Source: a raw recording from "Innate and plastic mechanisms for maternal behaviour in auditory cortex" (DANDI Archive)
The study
Mouse pups away from the nest emit ultrasonic distress calls, and virgin females can learn to retrieve them while co-housed with a mother and litter. The authors imaged calcium in excitatory or inhibitory neurons of female auditory cortex during tones, recorded pup calls and calls morphed in tempo.

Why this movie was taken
It is one of many recordings, not chosen for what it shows. This C57BL/6 pup-naive virgin was never co-housed; she is a control for hearing calls under the microscope on three consecutive days (this is day 2). Calls with changed inter-syllable intervals were played; sound times are not stored, so brightening cannot be tied to a sound. One grey panel: in vivo two-photon imaging of a calcium indicator (type not recorded) in excitatory neurons; a cell brightens as calcium rises with firing. Raw rate about 3.9 frames/s; the clip (0 to 58.62 s) is from raw frames 1593-1826 of 2020. A 5-frame running mean (1.3 s) and slight smoothing blur fast events; fine flicker is photon noise. Contrast is fixed; motion and bleaching are uncorrected. Scale and orientation unknown.

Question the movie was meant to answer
Do excitatory neurons in a pup-naive female's auditory cortex change their calcium signal while tempo-morphed pup calls are played, and which cells, when and how much?

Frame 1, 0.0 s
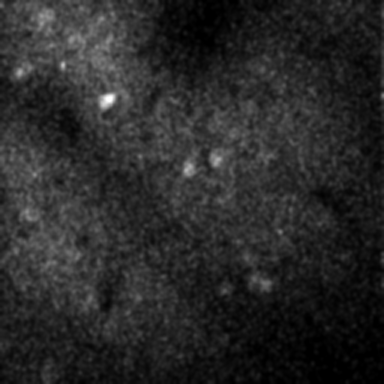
Excitatory neurons of the auditory cortex sit here in a mesh of dendrites and axons, the neuropil, and all of the labelled ones carry a calcium indicator. When such a neuron fires, voltage-gated channels admit calcium faster than pumps can clear it, so its cell body brightens quickly and fades over one to several seconds, depending on the indicator and the number of spikes. In awake rat auditory cortex, most neurons are silent much of the time and fewer than 5% are strongly driven by sound at any instant (PMC2214813). The experiment asks whether calls with altered syllable spacing recruit these cells in a female with no pup experience, in whom tuning to call tempo has not been shaped by co-housing.

At the start, most of the population looks quiet: the neuropil gives a weak, uneven glow, and only a few somata stand out, including a pair near the centre and a small cluster below it. One compact cell is far brighter than the rest, beside a faint ring that is probably a neighbouring soma with indicator excluded from its nucleus. That bright cell may be firing, or may simply hold much indicator or chronically high calcium; a single frame cannot decide. The dark bands are probably blood vessels, or their shadows, where light and labelled processes are lacking.

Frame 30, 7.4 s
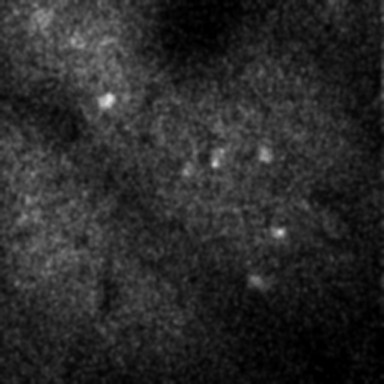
The brightest neuron settles its earlier ambiguity: it fires a strong burst. Its calcium climbs within about 1.3 s, enough to fill the soma and briefly show a short process, probably a proximal dendrite, then falls over the next 5 s to near its starting level. Trailing spikes, a large calcium load or slow release from the indicator could each stretch that decline. A small profile at the side edge beyond the central pair brightens and fades with this burst.

As this cell recovers, two others switch on together: from about 5.3 s one neuron beside the central pair and another nearer the lower cluster climb from near background, peaking at about 6.5 s, and both are still lit at 7.4 s. The surrounding neuropil does not brighten with them, which argues against focus drift across the field and fits sparse firing by individual cells. Within the central pair, the member nearer the dark band dims and recovers once in the first 3 s before fading, while its partner changes little. Whether calls or spontaneous activity drove these cells cannot be told.

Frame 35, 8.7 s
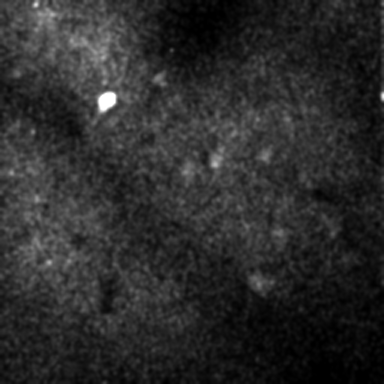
The brightest neuron fires again, so its first burst was not a one-off. Its calcium starts climbing again after 7.4 s, fills the soma to the display ceiling by about 8.2 s and stays there. The true peak is therefore hidden, and the averaging makes the onset look slower than it is. The short process reappears faintly, consistent with spikes invading a proximal dendrite and admitting calcium there too.

The two neurons that lit up earlier do the opposite: the one nearer the lower cluster loses about two-thirds of its remaining signal in this interval and the one beside the central pair nearly half, probably as pumps clear calcium after firing stops. Meanwhile, a small profile bordering the dark upper region and a spot at the top edge brighten, and the side-edge profile rises in step with the brightest neuron for the second time. They may be other neurons or processes joining in, perhaps through shared input. The established somata hold their positions, which argues against sideways movement, but a slight focus shift could contribute.

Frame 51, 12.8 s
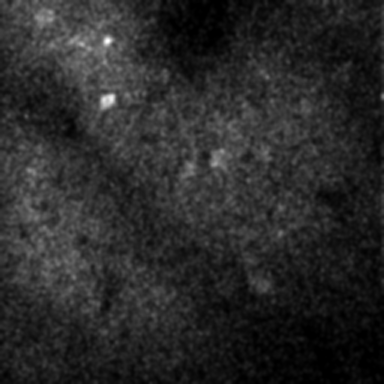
The brightest neuron is now clearing its calcium. Its rim, which is not saturated, begins to dim at about 9 s and has lost some 40% of its rise by 9.7 s, while the core stays at the display ceiling to about 10.0 s and then shrinks and dims, leaving a slightly uneven interior by 12.8 s. This second slow decline, again over several seconds, suggests the pace belongs to the cell and its indicator, although trailing spikes could also prolong it. The short process is lost by 9.5 s. That need not mean faster clearance in the dendrite, because the ceiling hides the start of the soma's fall and the faint process soon sinks into the neuropil.

As that cell declines, a smaller, compact profile farther into the bright neuropil switches on between 10.0 and 10.8 s, stays bright to about 12 s and starts to fade. It is probably a dendrite in cross-section or the cap of a soma. Its opposite timing argues that it belongs to another neuron. The profile beside the dark upper region and the edge spots fade, while the central pair stays nearly steady, so activity remains sparse and staggered.

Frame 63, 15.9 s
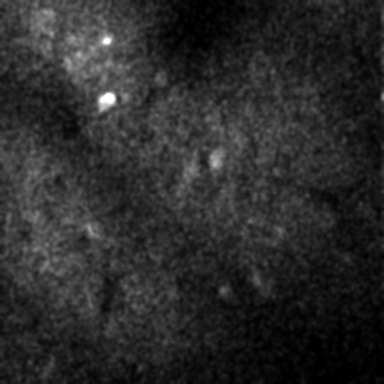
The brightest neuron fires a third time. Its calcium keeps falling until about 14.8 s, then climbs to the display ceiling by 15.9 s. Its rises now begin about 7 s apart, which could reflect repeated sound or an internal rhythm, but so few events cannot establish a period.

The compact profile deeper in the bright neuropil also repeats: it dims by 13.3 s, rebrightens by 14.3 s and is weakening as the bright neuron rises. Its lead of more than a second strengthens the case that it belongs to another cell.

Across the dark band, a short bent element lights up by 14.3 s and fades by 15.9 s, probably a calcium transient in a dendrite or the rim of a soma around a dark nucleus. The lower cluster and central pair meanwhile change outline, and a small profile beside the cluster, last seen in the first two seconds, reappears at the same site. A small calcium rise or a slight focus shift could do this, so I would not count these as clear firing.

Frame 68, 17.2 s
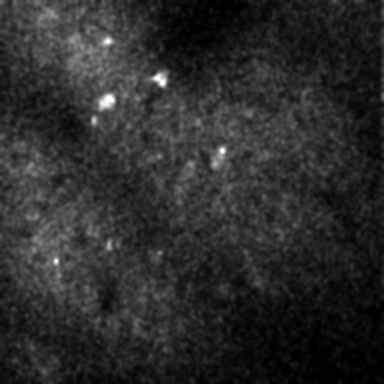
The neuron bordering the dark upper region probably fires here, although the tissue may also shift slightly in depth. That cell begins to brighten by 16.1 s, before most other changes, and by 16.9 s it is a bright, lobed profile with a short process. The lobes may be cytoplasm around a dark nucleus or adjoining dendrites, with calcium rising throughout.

From about 16.4 s, small bright spots appear at scattered sites, including one at one end of a central-pair cell, while the lower cluster and the bent element across the dark band fade. Such mixed gains and losses, with cells changing outline, could reflect a small brain movement, but the neuropil and vessel pattern changes only slightly, so local calcium rises in cut dendrites remain possible. Another spot lights up on the path that the brightest neuron's process took in its first burst, and keeps brightening after the soma has passed its peak. It may be that dendrite, with calcium rising late or a different cut in focus. The soma loses roughly a third of its latest rise by 17.2 s, which is compatible with ordinary calcium clearance.

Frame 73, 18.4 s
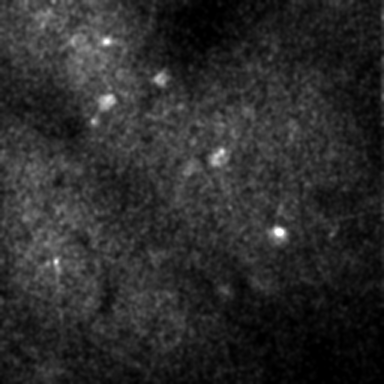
The neuron nearer the lower cluster, which fired near 6.7 s, fires again and more strongly. Its site is barely above background at 17.4 s, yet within about a second its compact core reaches the display ceiling, with a dimmer halo and a faint process pointing away from it by 18.4 s. The nearby neuropil does not brighten, and the signal returns at the site that lit before, so calcium entry into this one cell is the simplest reading. A slight shift of the tissue could add a little.

The brighter central-pair cell shows why some caution remains: its end spot weakens while its body fills out, which could be a changing optical slice or a modest calcium rise. The border neuron dims after 17.4 s, losing its process and sharp lobes, as calcium clearance would produce. The brightest neuron also fades below the ceiling, while the spot on its process path stays bright and only starts to weaken by 18.4 s. Activity still looks staggered rather than shared.

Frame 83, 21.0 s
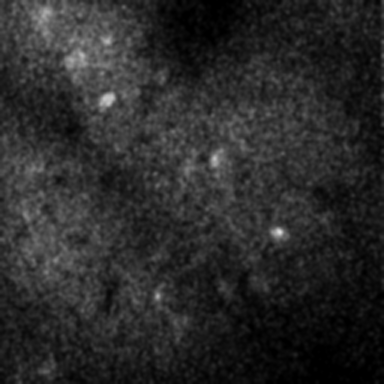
The neuron beyond the central pair is now clearing the calcium it took in near 18 s. Its core stays near the display ceiling until about 19.2 s, then shrinks and dims over the next 2 s without moving, and its process is lost. The border neuron falls more steadily, almost to background by 21.0 s. The brightest neuron does not fall with them: it brightens slightly to about 20.2-20.5 s before easing, which argues against one field-wide dimming. That bump is too small to call a fourth burst, and the spot below the cell disappears as it occurs, so a changing optical slice could explain both.

The central pair still changes outline, one cell gaining a tail and then losing it, so depth is probably still drifting. A small streak beside a narrow dark strip, probably a vessel, brightens from 19.2 s and fades by 21.0 s, perhaps a dendrite. A diffuse patch in the bright neuropil emerges only at the end, too late to interpret.

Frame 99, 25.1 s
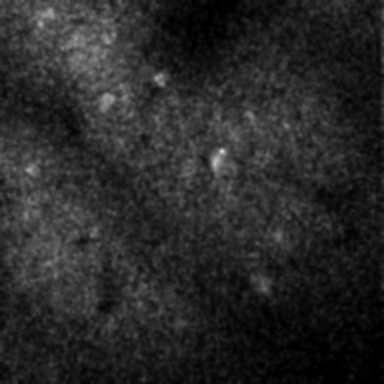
A neuron in the bright neuropil probably fires at the start of this interval: the diffuse patch noted at 21.0 s becomes a soma-sized profile by 21.8 s, then fades in place until it merges with the neuropil by about 25 s. As it declines, the border neuron brightens again, from near background at 22.3 s to a bright profile by 23.0 s, and is weakening by 25.1 s. This second rise strengthens the case that the border cell fires, although small dark gaps sharpening beside it mean a depth change may contribute.

The neuron beyond the central pair completes its calcium clearance, nearly reaching background by 23.8 s. The brightest neuron also declines gradually and shows no new burst some 10 s after its third rise began, which weakens the 7 s rhythm I raised earlier.

The brighter central-pair cell ends as a crescent around a dim interior, probably cytoplasm around its nucleus; a calcium rise or a changed optical slice could produce this.

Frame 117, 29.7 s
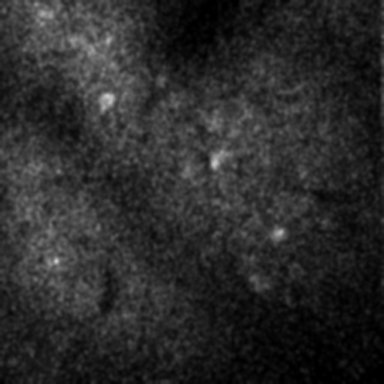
The brightest neuron fires a fourth time, about 10 s after its third rise began, so its bursts are not evenly spaced at 7 s. Its calcium jumps after 25.1 s, fills the soma to the display ceiling by 26.6 s and briefly shows the short process. About a quarter of the rise remains at 29.7 s. It leaves the ceiling sooner than in the second burst, perhaps because fewer spikes followed. The side-edge profile brightens with it, peaking near 26.4 s.

The border neuron fades as this cell rises, again out of step. Meanwhile the central pair and lower cluster dim to about 27.4 s and partly recover, while a dark gap across the dark band deepens then shrinks, which could come from a brief, small depth shift.

The compact neuron near the lower cluster, the one that fired near 6.7 and 18.9 s, is almost lost at 27.4 s and bright by 28.9 s. A third transient at the same place, with the same fast rise, makes firing the better reading than refocusing. A tiny spot across the dark band peaks at the same time, as it also did near this cell's previous burst, perhaps a dendrite sharing its input.

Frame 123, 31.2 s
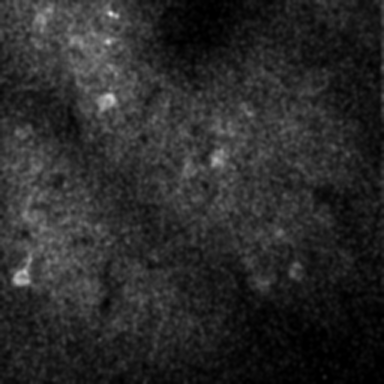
A neuron not seen before probably fires at the edge across the dark band. It shows as a faint ring by 30.2 s, brightens for about a second and is brightest near 31.2 s, with a tapering process joined to its soma. The ring is probably cytoplasm around an indicator-poor nucleus, and the process a proximal dendrite. Between bursts such a cell can be as dim as the neuropil, so calcium entry alone could make it appear.

Elsewhere, a ring-shaped soma emerges beside the lower cluster and paired spots appear at the top of the bright neuropil, both starting at almost the same time. That could be shared input to several sparse cells, or a small depth shift bringing several structures into the plane. The neuropil and vessels keep their usual pattern while these cells are bright, which argues against a large shift.

Meanwhile the compact neuron near the cluster loses about half its signal in 1.5 to 2 s, in line with calcium clearance after its firing near 28.9 s, and the tiny spot across the band fades with it. The brightest neuron brightens slightly without a new burst.

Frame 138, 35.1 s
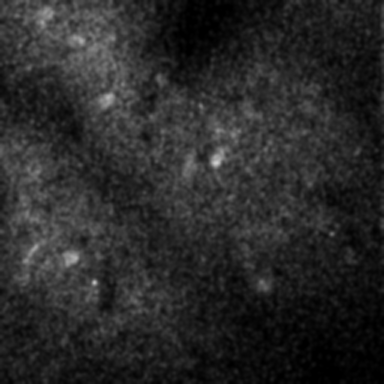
The edge neuron clears its calcium: its soma falls to about half by 32.3 s, fades to a faint ring and keeps a weak tail for another two to three seconds, while its process disappears first. The ring-shaped soma beside the lower cluster fades over the same two seconds. Both are faster than the brightest cell's recovery, perhaps because they fired fewer spikes, though leaving the plane could also speed the loss. The border neuron brightens as a small ring, peaks at about 32.8 s and weakens, probably a third and smaller transient in a cell that has already brightened twice.

Across the dark band, another neuron appears by 33.8 s as a ring, probably cytoplasm around an indicator-poor nucleus, and brightens to about 34.6 s before fading. A thin streak, perhaps a dendrite, and a tiny spot beside a narrow vessel emerge almost together with it. The coincidence fits shared input or a slight change of slice; the surrounding neuropil and the vessels do not visibly change. By 35.1 s the ring's centre has filled in, as calcium-bright cytoplasm above the nucleus or a cut nearer the cell's cap would look.

The brighter central-pair cell becomes compact and brightens, while the brightest neuron shows no new burst.

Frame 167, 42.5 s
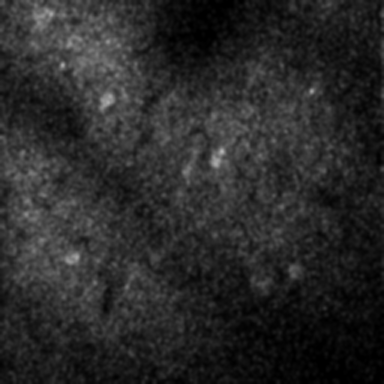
The brightest neuron rests here: its calcium signal sinks to the lowest level so far and shows no burst, its longest pause yet, about 17 s since its fourth rise began, which further weakens any regular rhythm.

Across the dark band, the ring-shaped neuron, filled in at 35.1 s, is a faint ring by 36.3 s, a broader pale oval at 37.6 s and lost at 38.9 s. It returns at the same site as a crescent by 39.9 s and remains at about two-thirds of its earlier peak, compact again, to 42.5 s. A second, weaker burst is probable, since the neuropil around it keeps its pattern throughout; the changing outline still allows a small shift in depth. The nearby streak vanishes by 36.3 s and the tiny spot soon after.

The brighter central-pair cell also shrinks to a point at 38.9 s, then brightens and regains two lobes near 41 s. The neuron beside the lower cluster that appeared near 31 s emerges again as a ring and fills in by 42.5 s, brightening in two steps. These rises overlap, so common input or a common small movement could link them. Brief spots at scattered sites are perhaps dendrites cut across.

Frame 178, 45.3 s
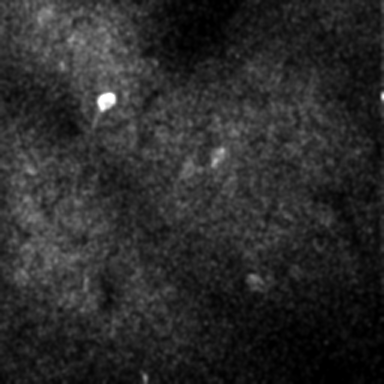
The brightest neuron fires a fifth burst, ending a pause of about 19 s since its fourth rise began, so its firing is irregular. Its soma dims slightly to about 44 s, begins to brighten by 44.8 s and reaches the display ceiling by 45.3 s without moving. The short process is already visible at 44.8 s, when the soma is only modestly brighter, which fits spikes quickly carrying calcium entry into a proximal dendrite, though a better-aligned slice could also reveal it.

The side-edge profile beyond the central pair brightens over the same half second, as it has with every earlier burst, though only weakly with the third. That could mean shared input, a distant process of the same cell, or an imaging artefact at the edge. Another edge profile, across the dark band, appears earlier, by 44.0 s.

The ring-shaped neuron across the dark band and the one beside the lower cluster fade before the burst, as calcium clearance would produce, while the central pair blurs and then sharpens. A small depth shift may contribute just before the burst, but could not produce the brightest neuron's large rise.

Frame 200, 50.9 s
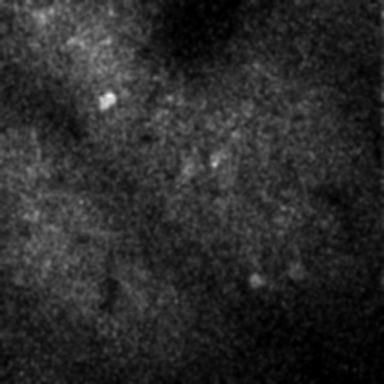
The brightest neuron spends this interval clearing the calcium from its fifth burst. Its soma is fullest at about 46 s, then dims in place with brief halts near 48 and 50 s that may be a few extra spikes, leaving an uneven interior by 50.9 s. The short process weakens from 46 s and is gone by about 48 s, while the soma is still bright. This repeated slow recovery again points to the cell's own pumps and indicator, though trailing spikes could prolong it.

The side-edge profile falls sharply after its peak, holds at an intermediate level to about 48 s and is nearly gone by 50.9 s. Its course resembles that of the brightest cell's unsaturated rim, so the two signals remain coupled in recovery as well as onset.

A tiny spot between the brightest neuron and the dark upper region peaks near 49.1 s and has almost vanished by 50.9 s, perhaps calcium in a dendrite cut across. A lower-cluster neuron becomes compact and reaches its brightest level of the clip so far at about 48.1 s, then fades over some 3 s. That is compatible with a calcium transient, though a dark gap sharpening across the dark band leaves room for a small depth shift. Its neighbour emerges only at the end.

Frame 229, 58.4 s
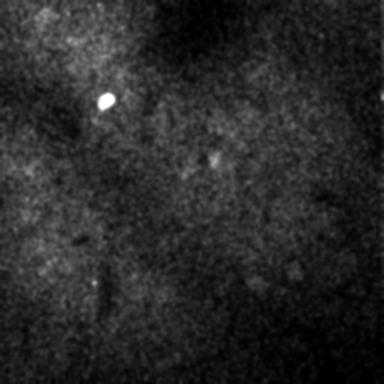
The brightest neuron fires a sixth burst, about 10 s after its fifth began. It is still above its resting level when it stops falling near 52.2 s; it then brightens modestly at 53.2-53.8 s, perhaps from a few spikes, and dips again before the main rise starts at about 54.6 s and reaches the display ceiling by 55.3 s. The short process lights with it but peaks later, near 56.5 s, and a faint trace remains at 58.4 s. The soma's unsaturated rim peaks near 55.8 s, so this time the dendrite does not recover ahead of the cell body.

The side-edge profile brightens by 54.8 s, peaks near 55.8 s and weakens, completing a rise with all six bursts. Such tight pairing makes a common source or shared input likely, though an edge artefact remains possible.

The neuron nearer the lower cluster that fired near 6.7, 18.9 and 28.9 s brightens weakly at 52-53.5 s. A lower-cluster neuron fades by 54.8 s as its neighbour brightens, and the dark gap beside the central pair comes and goes, which may include a slight depth shift. Near the clip's end, one cell has fired strongly and repeatedly and a few others more weakly. None of this can be linked to a call.

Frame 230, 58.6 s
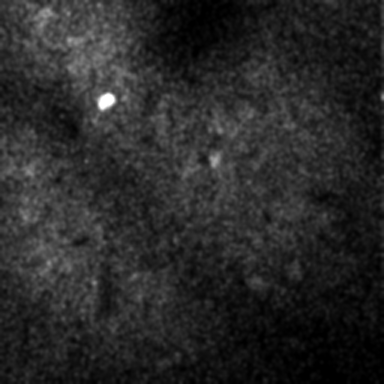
The population does not visibly change in this last quarter second. The brightest neuron still holds a high calcium load from its sixth burst, its soma at the display ceiling about 3 s after reaching it. That fits the slow clearance seen after earlier bursts, though continued spiking could hide above the ceiling, and the clip ends before the cell recovers. The central-pair cell, the lower cluster and the side-edge profile keep their outlines. The tiny spot beside the narrow vessel is fading, but too small to assign to a cell. Averaging also makes neighbouring frames share most of their data, so this stillness says little about fast firing.

Over the whole clip, one excitatory neuron bursts six times at irregular intervals of about 7 to 19 s. A second, nearer the lower cluster, probably fires three times about 10 to 12 s apart, and several others once to three times. Small depth shifts may add to the weaker changes but do not explain the main ones. Without sound times, call-driven and spontaneous firing cannot be separated.

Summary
Excitatory neurons admit calcium when they fire, and the indicator reports it until pumps clear the load. Here one cell dominates. The brightest neuron bursts six times, with rises beginning near 0, 7.4, 14.8, 25.2, 44.7 and 54.6 s, then recovers over several seconds. It saturates the display in every burst, hiding the peaks. At 0.0 s it is already brighter than at 25.1 or 42.5 s, so the clip does not open at its resting level.

Others probably fire more weakly. The neuron between the central pair and the lower cluster brightens at one site near 6.7, 18.9 and 28.9 s. A cell beside the central pair joins it near 6.4 s only. A compact profile in the bright neuropil rises near 11.3 and 14.3 s, the border neuron near 17, 23.6 and, weakly, 32.8 s, and a deeper soma near 21.8 s. Ring-shaped neurons near 31 and 34.6 s rise and fade like the other transients. The mostly staggered timing without a shared neuropil rise fits sparse firing, as known from awake rat auditory cortex (PMC2214813). The neuropil and vessels keep their pattern all through, so large depth drift is unlikely; small shifts may contribute to changing outlines.

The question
Partly. Yes, at least one excitatory neuron changes its calcium strongly and repeatedly. The brightest neuron is at the ceiling at 15.9 and 58.6 s but modest at 25.1 and 42.5 s, while holding its position. Saturation and uncorrected background prevent a true amplitude. The neuron near the lower cluster, the compact profile and the border neuron very probably change too; the central pair and lower cluster are less certain. The movie cannot show that calls or their tempo caused any event: sound times are missing, and burst intervals of about 7 to 19 s are irregular.

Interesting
1. One neuron carries most of the clear activity. It could be unusually excitable, strongly driven by sound, or overfilled with indicator. The bursting is nearly certain, its cause unknown. A cell at the same place also bursts in two other recordings of this field, one with unaltered calls, so its activity is not special to changed tempo. Compare silent and sound blocks, and record its spikes.

2. The short process beside this neuron fades faster than the soma in the first burst and probably in the fifth, but peaks later than the soma's rim in the sixth, and a spot on its path outlasts the third. Faster dendritic clearance is therefore not established; extra dendritic calcium entry or small changes of slice could explain the difference. Confidence is low. Test with unsaturated, faster, motion-corrected imaging of both compartments.

3. The side-edge profile rises with all six bursts of the brightest neuron, at about the same level. An edge artefact is possible, but another bright profile directly above that neuron leaves no such trace, and the strength of the pairing varies between bursts and recordings. A distant process of the same cell or a strongly coupled partner is at least as likely. Confidence is low to moderate. Shift the field sideways: a real structure should move inward and keep its own time course.

